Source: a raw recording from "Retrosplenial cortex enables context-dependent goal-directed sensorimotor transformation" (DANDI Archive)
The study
Thirsty head-fixed mice lick for water within 1 s of a 3 ms whisker deflection, rewarded only in one of two alternating background noises; licking after a 10 ms tone is always rewarded. It asks how context changes cortical activity from sensation to movement.

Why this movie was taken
One of many sessions combining imaging with a laser aimed at one site per trial to excite inhibitory neurons (VGAT-ChR2, inferred). Awake mouse PB187, left dorsal cortex through the skull; jRGECO1a, brighter means more population calcium. Blood volume and laser light also alter brightness. One dF/F panel, anterior right, lateral up, midline at bottom; 27.8 µm pixels; 0.1 s per frame (5 averaged). Each pixel's 25th percentile is subtracted; no haemodynamic, motion or bleaching correction. Four 5 s trials are joined, so the picture jumps every 5 s. Brown noise, whisker unrewarded. Stimuli: 1 s whisker; 6 and 11 s none; 16 s tone. Licks: ~11.2 s (no water), ~16.6 s (water). Laser, 1 s from each time: (x 61%, y 74%), control site off left edge twice, then (16, 31). Approximate atlas positions: whisker S1 (36,42), whisker M1/M2 (70,81), tongue/jaw M1 (74,52), retrosplenial (43,90).

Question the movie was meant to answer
Does cortical fluorescence change around the stimuli, laser periods and licks, and if so where and when?

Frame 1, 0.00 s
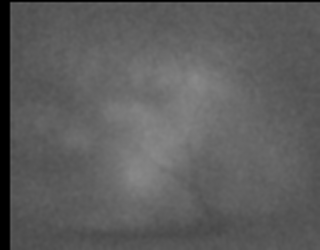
The dorsal cortex of one hemisphere is filmed here in an awake, thirsty mouse, with jRGECO1a reporting the pooled calcium of many neurons, including their dendrites and axons. A whisker deflection normally reaches whisker S1 through brainstem and thalamus within tens of milliseconds, then spreads to whisker motor cortex; if the mouse decides to lick, tongue/jaw motor cortex and much of the dorsal cortex usually join in. Here brown noise makes the whisker unrewarded, whereas the tone still earns water. Laser light should drive ChR2-expressing inhibitory neurons, which silence nearby pyramidal cells, testing what each site contributes.

At this moment, one second before the whisker stimulus, the cortex is in ongoing, spontaneous activity. Calcium is modestly and unevenly raised across somatosensory cortex, in a patchy band that includes whisker S1 and continues anterolaterally, probably into limb and face areas, with another patch medially, toward parietal cortex. Whisker motor cortex and the tissue along the midline are dimmer. Since no stimulus has arrived, this pattern probably reflects arousal, posture or small self-generated movements, though blood volume could contribute. The dark strip at the midline probably follows the sagittal sinus, so it need not mean quiet neurons.

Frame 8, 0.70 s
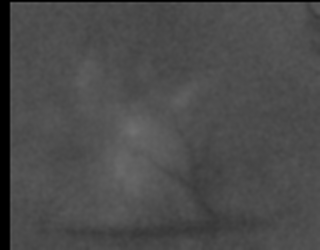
Before any stimulus or laser pulse, the cortex passes through a short spontaneous bout that flares and then subsides. Calcium peaks at about 0.1 s in limb and trunk somatosensory cortex and the adjoining parietal cortex. It falls quickly, rebounds weakly in the same region around 0.4–0.5 s, and is low by 0.7 s, leaving a faint focus just anteromedial to whisker S1. Whisker S1 itself has a small focus at 0.1–0.2 s, so its neurons can activate without the experimental deflection, perhaps through self-generated whisking.

Patches rising and fading within 100–200 ms fit changing population firing better than blood volume alone, which usually varies more slowly. Posture or limb movement, or a shift in arousal, could drive them, but behaviour is not visible here. The wider dimming, with the midline sinus and a branching vessel standing out more darkly, may include a haemodynamic contribution. Whisker input will therefore arrive on a falling, still uneven baseline.

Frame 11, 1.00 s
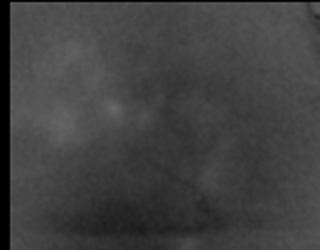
Whisker S1 is probably receiving the deflection's input now. A compact calcium focus brightens at its expected position, standing about 1.5% above the surrounding tissue instead of 0.6%, while a separate focus just anteromedial to it disappears. That fits thalamic excitation of local cortical neurons, and the same spot brightens at whisker onset in other trials of this mouse. Because whisker S1 already glowed faintly at 0.8–0.9 s, self-generated whisking may contribute. No distinct whisker M1/M2 response has emerged.

Spontaneous activity continued up to the stimulus. Medial somatosensory and parietal calcium shrank into a focus by 0.9 s, as a second one appeared farther anterior, at about tongue/jaw somatosensory cortex. A posterolateral patch, perhaps visual cortex, also began before the stimulus and persists.

In this same frame, medial and frontal cortex dim abruptly, most deeply around retrosplenial cortex, which falls from about −2 to −3.5%. The laser turns on now, so recruited inhibition may be withdrawing excitation across connected areas, although a spontaneous fall or blood-volume change remains possible. Faint brightening near the laser site is probably the calcium-independent photoswitching that blue light causes in jRGECO1a [PMC4846379], and it would mask local silencing.

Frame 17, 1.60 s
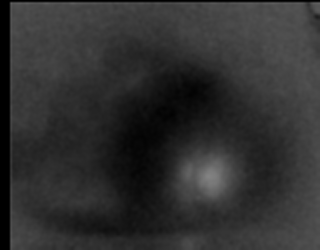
The inhibitory neurons recruited by the laser are probably silencing the cortex around the target. A dim ring appears by 1.1 s and deepens on its posterior and lateral sides, across limb, parietal and tongue/jaw somatosensory cortex, reaching about −5% at 1.6 s. Added light cannot darken tissue, and the onset is too fast for blood volume alone, though that may contribute later. The bright core builds within about 0.2 s and then holds constant while everything around it keeps falling, so it is more like jRGECO1a photoswitching than pyramidal firing. It also hides part of whisker motor cortex.

Whisker S1's compact focus is strongest at 1.1 s and nearly gone by 1.2 s, fitting a brief sensory response. A broader patch just anterolateral appears at 1.3–1.4 s, perhaps reafference from whisking or spontaneous activity. The posterolateral patch peaks at 1.1–1.2 s and collapses by 1.4 s. Tongue/jaw motor cortex stays dim, consistent with no lick.

Retrosplenial cortex stays 4–5% below baseline throughout the light, which fits a sustained loss of excitation during the laser.

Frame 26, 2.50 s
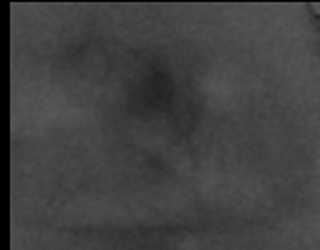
Inhibition recruited by the laser probably takes much of the dorsal cortex out of action, then releases it after the light stops. Between 1.6 and 2.0 s, tissue more than 3% below baseline grows from about a third to two-thirds of the imaged field, spreading from limb, tongue/jaw and parietal cortex over whisker S1 and visual cortex, while retrosplenial cortex, already low, sinks further. The centre passes the display limit of about −6%, so its full depth is hidden. Such spread fits photoinhibition, which in other work reduces firing more than a millimetre away as neighbouring neurons lose excitation from one another [PMC6892606], though a spontaneous fall may add.

Recovery begins around 2.1 s and is uneven. Frontal and retrosplenial cortex are well on their way by 2.2 s, while whisker, limb and tongue/jaw somatosensory cortex are still 4–5% down and reach about −1.5 to −2% only by 2.5 s. That is fast for blood volume alone. The core fades over 0.1–0.2 s after the light, as expected of photoswitching more than of direct light. A small dim focus anterolateral to whisker S1 remains at 2.5 s, either slow recovery or blood volume. Tongue/jaw motor cortex shows no activation, consistent with no lick.

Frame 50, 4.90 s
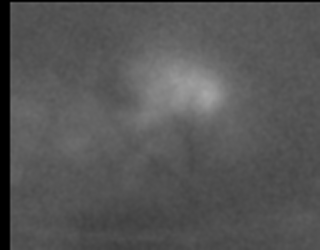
With no stimulus, laser or recorded lick response, the cortex goes on switching local populations on and off by itself. Calcium rises at 2.9 s in a patch at and just lateral to tongue/jaw somatosensory cortex, then in visual or nearby posterior cortex around 3.4 s. At 3.4 and again at 3.7 s a broad area from somatosensory into frontal cortex goes dim, including tongue/jaw motor cortex, while posterior cortex stays brighter. At 3.9 s a dark patch anterior to whisker S1 borders a small active tongue/jaw focus. The dark patch itself lights up at 4.1 s and is dim again by 4.3–4.5 s as the tongue/jaw area brightens. By 4.8–4.9 s both are active, in a broad, strong zone reaching 5–6%. Whisker S1 itself stays relatively dim.

Such shifting patches fit changing local firing, driven perhaps by small mouth or face movements or by synchronized up and down states of quiet wakefulness; blood volume could add to the broad dimming. The dips here reach about 4% over less than a tenth of the imaged field, far less than the laser-period loss at 1.6–2.0 s, so recruited inhibition remains the better explanation for that loss.

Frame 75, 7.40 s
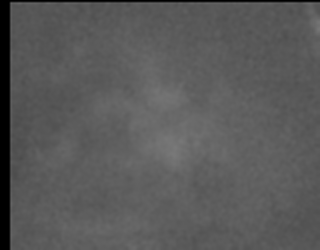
A new trial starts at 5.0 s, so the first change is a join, not physiology. With no stimulus or recorded lick response, local populations again turn on and off spontaneously: a focus at about tongue/jaw somatosensory cortex at 5.3 s is gone by 5.7 s, as patches appear near whisker S1 and in medial somatosensory cortex. A small focus near auditory cortex follows at 5.9 s.

Then visual and adjacent posterior cortex lose calcium signal with the laser. The fall begins at 6.0 s and reaches about −3.5% by 6.1 s. It lifts briefly at 6.2 and 6.5 s, is deepest at 6.4 s, when retrosplenial cortex joins, and stays at −4 to −5% until 7.0 s. It is half recovered by 7.1 s and gone by 7.4 s. This exceeds the earlier laser-free dips there and matches the light's timing, and another control-site trial of this mouse shows a similar fall, whereas a calcium-insensitive mouse changes by less than 1%. The off-edge control is therefore probably not inert in this mouse: scattered light may recruit nearby inhibitory neurons, although a response to seeing the light remains possible. Blood volume alone fits poorly.

Suppression stays mostly local: small foci beside whisker S1 at 6.2 s and anterolateral to it at 6.6 s show that activity continues there. By 7.4 s, weak central somatosensory patches resume.

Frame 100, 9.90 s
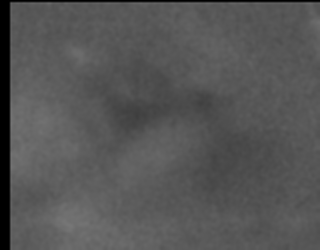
With no stimulus, laser or recorded lick response, the cortex moves from patchy, alternating activity into a stronger spontaneous bout, then partly shuts down. Central limb somatosensory cortex is active at 7.6–7.8 s but dim by 8.2 s, as calcium rises around it near whisker S1, laterally and in tongue/jaw somatosensory cortex. At 9.3 s limb cortex dips again beside an active patch anterolateral to whisker S1. The bout then flares from that patch at 9.4 s into lateral tongue/jaw somatosensory cortex at 9.5 s and limb cortex at 9.6 s, while whisker S1 stays dim. By 9.9 s most of this and part of frontal cortex are dim. Neighbouring populations switching in opposite directions argue against a global blood-volume change or brain movement; small mouth or limb movements or local up and down states could drive them.

Visual cortex behaves differently: its patch builds in one place from 7.8 to 9.6 s and is only fading at 9.9 s. Starting about 0.8 s after laser-off, this looks too late for simple rebound from inhibition; arousal or a slow haemodynamic contribution is possible. These unaided swings leave visual cortex bright, so the dimming at 6.1–7.0 s still looks tied to the laser.

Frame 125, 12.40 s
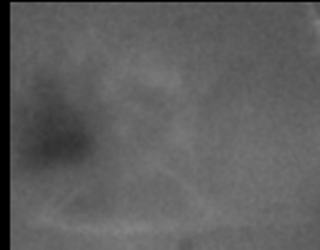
The lick at about 11.2 s comes without clear recruitment of tongue/jaw motor cortex, which stays near or below baseline from 11.0 to 11.3 s. Tongue/jaw somatosensory cortex does take part briefly. After the trial join at 10.0 s, a band from lateral sensory into frontal cortex, including both tongue/jaw areas, goes dim by 10.7 s, before the laser. A compact tongue/jaw somatosensory focus then lights at 10.9 s and again at 11.1 s, just before the lick, perhaps from early mouth movement, although similar foci arise spontaneously. By 11.5–11.6 s calcium rises in limb and parietal cortex, with a small focus at whisker S1, perhaps feedback from movement around the lick; no water reward is involved.

Visual cortex, bright at about 3% until 10.9 s, drops by 4% within 0.2 s of the off-edge laser, is at −1.3% by 11.1 s, partly lifts at 11.6 s and is deepest at 12.0 s. Repetition of the 6.1–7.0 s loss, with the same abrupt onset, makes a laser effect credible, probably through scattered light recruiting inhibition. Yet it lifts under constant light, rises at 12.1 s and falls again at 12.2–12.4 s after laser-off, so a visual response to the light, a spontaneous down state or rising blood volume may contribute.

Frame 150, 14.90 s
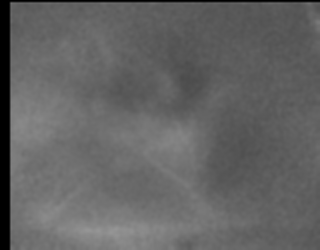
Visual cortex comes back online late, while spontaneous activity resumes elsewhere without stimulus or laser; further licks would not be listed. Its signal is still low at 12.4 s, 0.4 s after laser-off, mostly restored by 12.8 s and no longer dark by 13.2 s. Direct inhibition should end sooner, and the previous trial had recovered by this delay, so a spontaneous down state or slow haemodynamics probably prolonged it.

At 12.8 s a band of somatosensory cortex, including whisker S1, is active, then breaks into smaller foci. Limb somatosensory and visual cortex are active at 14.1 s. A strong focus flares at 14.3–14.4 s at and just lateral to tongue/jaw somatosensory cortex, then extends back toward whisker S1 by 14.5 s as two parts. By 14.9 s this territory has gone dim and limb cortex is active again. Small mouth or limb movements or local up and down states could drive this alternation. Tongue/jaw motor cortex ends dim.

The midline sinus and branching vessels now look brighter than nearby tissue, the opposite of 0.7 s, and most of the cortex has drifted up by 1–2%, so changing blood absorption or slight brain movement probably adds to the slower trends.

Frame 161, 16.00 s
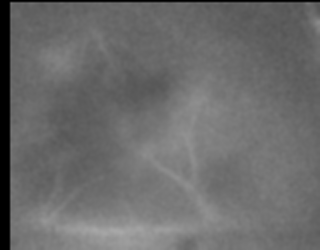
The cortex enters the tone trial still spontaneously active, and the laser's effect is visible before any tone response. The whole field starts this trial about 2.4% above baseline, against 1% or less in earlier trials, from arousal, slow blood changes or both. After the join at 15.0 s, calcium is high just anterior to whisker S1 at 15.1–15.2 s. By 15.3–15.4 s the strongest focus has shifted to about tongue/jaw somatosensory cortex, and by 15.6 s it has faded. Activity passing between connected areas, perhaps during small mouth movements, could explain this. Visual cortex dips at 15.6 s but is active again until 15.9 s.

At 16.0 s a compact patch appears near the posterolateral laser target. It is displaced from its target in the same direction and by the same amount as the first trial's core, so it is almost certainly laser light or jRGECO1a photoswitching, not a tone-evoked auditory response. The visual patch halves in the same frame, so recruited inhibition probably contributes. Dimming just anterolateral to whisker S1 strengthens sharply, but it had begun by 15.8 s, before the light, so the laser cannot fully explain it. Tongue/jaw motor cortex shows no distinct focus 0.6 s before the lick.

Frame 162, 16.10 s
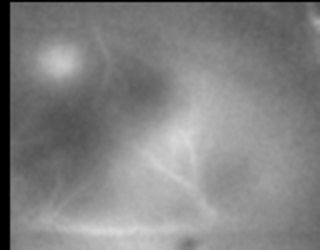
The cortex now begins a broad activation about 0.5 s before the lick: within about 0.1 s calcium rises together across limb, parietal and retrosplenial cortex and forward into frontal cortex, most strongly in limb somatosensory cortex, which gains nearly 5%. No earlier laser onset produced this, so sound reaching association and motor areas, arousal or the start of the lick is more likely than light. In other trials of this mouse a similar rise precedes licks cued by a whisker deflection and is absent when the deflection is ignored, so it probably reflects the initiated response more than the tone itself. The rise is too fast for blood volume alone. Tongue/jaw motor cortex gains about 3% without its own focus, while tissue just lateral to tongue/jaw somatosensory cortex also starts to brighten, as expected if mouth movement is being prepared or has begun.

The compact posterolateral focus brightens abruptly, as the first trial's laser core did by 1.1 s, confirming it as laser light or photoswitching. Visual and adjacent posterior cortex darkens despite the wider rise, fitting laser-recruited inhibition. The dim patch anterolateral to whisker S1 persists, and whisker S1 shows no clear activation.

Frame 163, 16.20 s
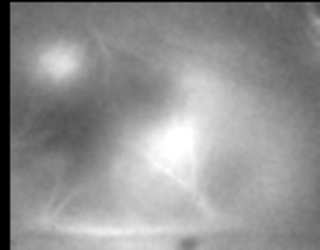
The activation now concentrates in limb somatosensory cortex, where calcium gains nearly another 4% after almost 5% in the frame before, making the strongest focus so far and reaching the display limit of 12.5%. An arm extends anterolaterally and ends in a separate patch on the lateral side of tongue/jaw somatosensory cortex, near 9%. The limb territory flared spontaneously at 0.1 s, though less than half as strongly, so this probably reflects limbs, trunk and mouth starting to move, through sensory feedback or motor-related input, rather than sound alone. Behaviour is not visible, so arousal remains possible. Blood volume is too slow to cause this jump.

Frontal cortex, including tongue/jaw motor cortex at 7.5%, rises more weakly and still has no focus of its own, about 0.4 s before the lick; early movement preparation is possible, but not specific here. Near whisker M1/M2, a patch stays relatively dim.

Whisker S1 brightens only slightly, at the edge of the limb activity, and the dim patch anterolateral to it begins to fill in. The laser core changes little, while nearby visual cortex stays dark, consistent with continuing local inhibition amid wider excitation.

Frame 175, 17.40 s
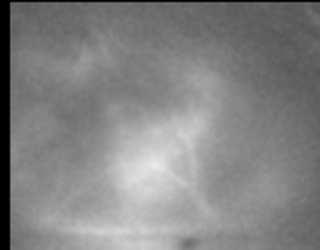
The cortex is most active around the rewarded lick, then settles into a smaller posterior focus. Limb somatosensory calcium eases at 16.4 s, surges to its largest extent at 16.6 s and fades by 17.0 s. A second focus, at and just lateral to tongue/jaw somatosensory cortex, exceeds 10% from 16.3 s, before the lick, and holds there until 17.0 s, so mouth movement and its sensory feedback are likelier than water alone. Tongue/jaw motor cortex climbs to about 8.5% at 16.6 s within the broad frontal rise, without its own focus, then falls below 4% by 17.4 s. Activity has by then moved posteromedially, into trunk or parietal cortex, perhaps through postural feedback; whisker S1 glows faintly. Other licks by this mouse, without any laser, bring much the same pair of foci, so the pattern probably belongs to licking and the movement around it.

Visual cortex darkens most at 16.8–17.0 s, then recovers by 17.2–17.3 s as the laser core vanishes. That matched ending strengthens the case for laser-recruited inhibition, and it makes auditory firing an unlikely source of the core. Inhibition evidently did not prevent the lick.

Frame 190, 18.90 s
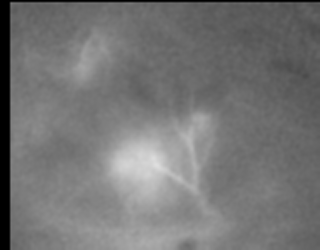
After the rewarded lick, trunk and limb cortex keeps firing in bouts instead of returning straight to rest. The posteromedial focus, in trunk, hindlimb or parietal cortex, contracts and brightens at 17.6 s, then weakens by 17.9 s. At 18.0–18.1 s whisker S1 takes a turn: a compact focus lights at its position and carries it to about 6.5%, its highest level so far, with no whisker stimulus, perhaps from self-generated whisking. The posteromedial focus reignites by 18.2 s alongside a separate anterior focus between forelimb and tongue/jaw somatosensory cortex. The two merge at 18.4–18.6 s and fade by 18.9 s. Swings this fast fit changing population firing better than blood volume; posture, limb or continued mouth movement during drinking could drive them, but similar bouts occurred spontaneously.

Tongue/jaw motor cortex shows no focus of its own and frontal cortex ends dim. Later licks are not listed, so a link to drinking can be neither shown nor excluded. Tissue just anterior to whisker S1 remains dim.

The branching vessels stay bright as neighbouring tissue fades, whereas the midline sinus dims after 18.4 s. A vessel-like streak near the former laser target also persists, so blood absorption or slight brain movement probably contributes there, more than lingering laser effects.

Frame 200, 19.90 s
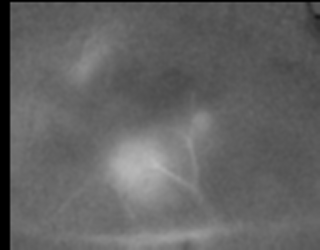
The trunk, hindlimb or parietal population flickers and then quiets as the cortex winds down about 3 s after the rewarded lick. Its calcium peaks at 19.1–19.2 s, peaks again at 19.4–19.5 s, and then falls by about a quarter by 19.9 s, staying in one place. The second peak is shared: nearly the whole field rises by about 0.8% at 19.4 s and falls together by 19.6 s, so it could be arousal, movement of the animal or an optical and blood effect more than local firing. Sustained posture or hindlimb movement ending could explain the local decline. Extra blood delivered after firing normally absorbs more light, so it may add to the slow fall.

Other areas join little. Visual cortex shows a weak patch at 19.2–19.5 s, mostly gone by 19.6 s, while cortex anterolateral to whisker S1 is darkest at 19.9 s. Frontal and tongue/jaw motor cortex decline to about 1%; whether licking continues is not recorded.

The small anterior focus, beside the branching vessels and between forelimb and tongue/jaw somatosensory cortex, rises and falls with the trunk focus, halving between 19.4 and 19.9 s, so it may mix neuronal and vascular signal. The sinus narrows into a bright line and a dark edge enters the anterolateral corner from about 19.4 s, suggesting slight movement.

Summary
Dorsal cortex combines sensory input, ongoing body signals and movement commands, and excitation is checked by local inhibitory neurons. Here spontaneous activity dominates. Limb, parietal and tongue/jaw somatosensory populations flare and fall within 0.1–0.5 s (0.1, 4.9, 9.5, 14.3–14.5 s), too fast for blood volume alone.

The whisker deflection at 1.0 s brings a small focus in whisker S1 that peaks at 1.1 s and is nearly gone by 1.2 s. No lick follows. Cortex around the first laser target dims until about 2.0 s, when some two-thirds of the imaged field is more than 3% below baseline, and recovers by about 2.5 s, probably through recruited inhibition. During the off-edge laser periods, visual cortex drops within 0.1–0.2 s of light onset (6.1–7.0 s, and from 11.1 s to beyond 12.4 s).

After the tone at 16.0 s, calcium rises broadly at 16.1 s, concentrates in limb and then also tongue/jaw somatosensory cortex by 16.2–16.3 s, and is most extensive at the 16.6 s rewarded lick. Visual cortex near the laser stays dark until about 17.2 s. Trunk and limb bouts continue to 19.5 s, then decline.

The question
The movie answers partly. Fluorescence clearly changes around the tone and rewarded lick: broadly at 16.1 s, then to at least 12.5% in limb cortex and over 10% beside tongue/jaw somatosensory cortex by 16.3–16.6 s. Tongue/jaw motor cortex reaches about 8.5% without its own focus. A similar rise precedes whisker-cued licks in another recording of this mouse, so it is not specific to the tone. The unrewarded 11.2 s lick shows no clear motor recruitment, only brief tongue/jaw somatosensory foci at 10.9 and 11.1 s. The whisker response at 1.0–1.1 s is small, but it is the sharpest whisker S1 focus in the movie and recurs in other trials of this mouse; earlier faint glow leaves some doubt. Laser periods bring bright cores near visible targets, which are light or jRGECO1a photoswitching, and nearby dimming (1.1–2.0, 16.1–17.0 s). The first laser's dimming covers far more cortex than any laser-free dip. Single trials and overlapping stimulus and laser still prevent firm causal conclusions. Context cannot be compared, because only brown noise was shown.

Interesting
1. Limb and tongue/jaw somatosensory cortex together dominate around the rewarded lick, and trunk or parietal cortex keeps flaring for nearly 3 s. This could reflect mouth and postural movement with its feedback. The pattern is clear and resembles other licks by this mouse, but the cause is uncertain because smaller bouts occur spontaneously and later licks are not listed. Body and tongue video, with a regression across many trials, would test it.

2. Visual cortex dims in both off-edge laser periods, once outlasting the light by at least 0.4 s. A similar fall occurs in another control-site trial of this mouse, not in a calcium-insensitive mouse, and not clearly in two other mice that were licking. Scattered light may recruit inhibition, or the mouse may see the laser. Confidence is fairly high that the laser matters in this mouse, low about how. Opsin-negative mice with a calcium indicator, masking light and electrical recording would separate these.

3. Adjacent sensory populations switch in opposite directions, as at 3.9–4.5 and 14.5–14.9 s. This could be local up and down states or sequential mouth, face and limb movements. The alternation is fairly certain, its origin is not. Haemodynamic correction with simultaneous electrophysiology and behavioural video would distinguish them.

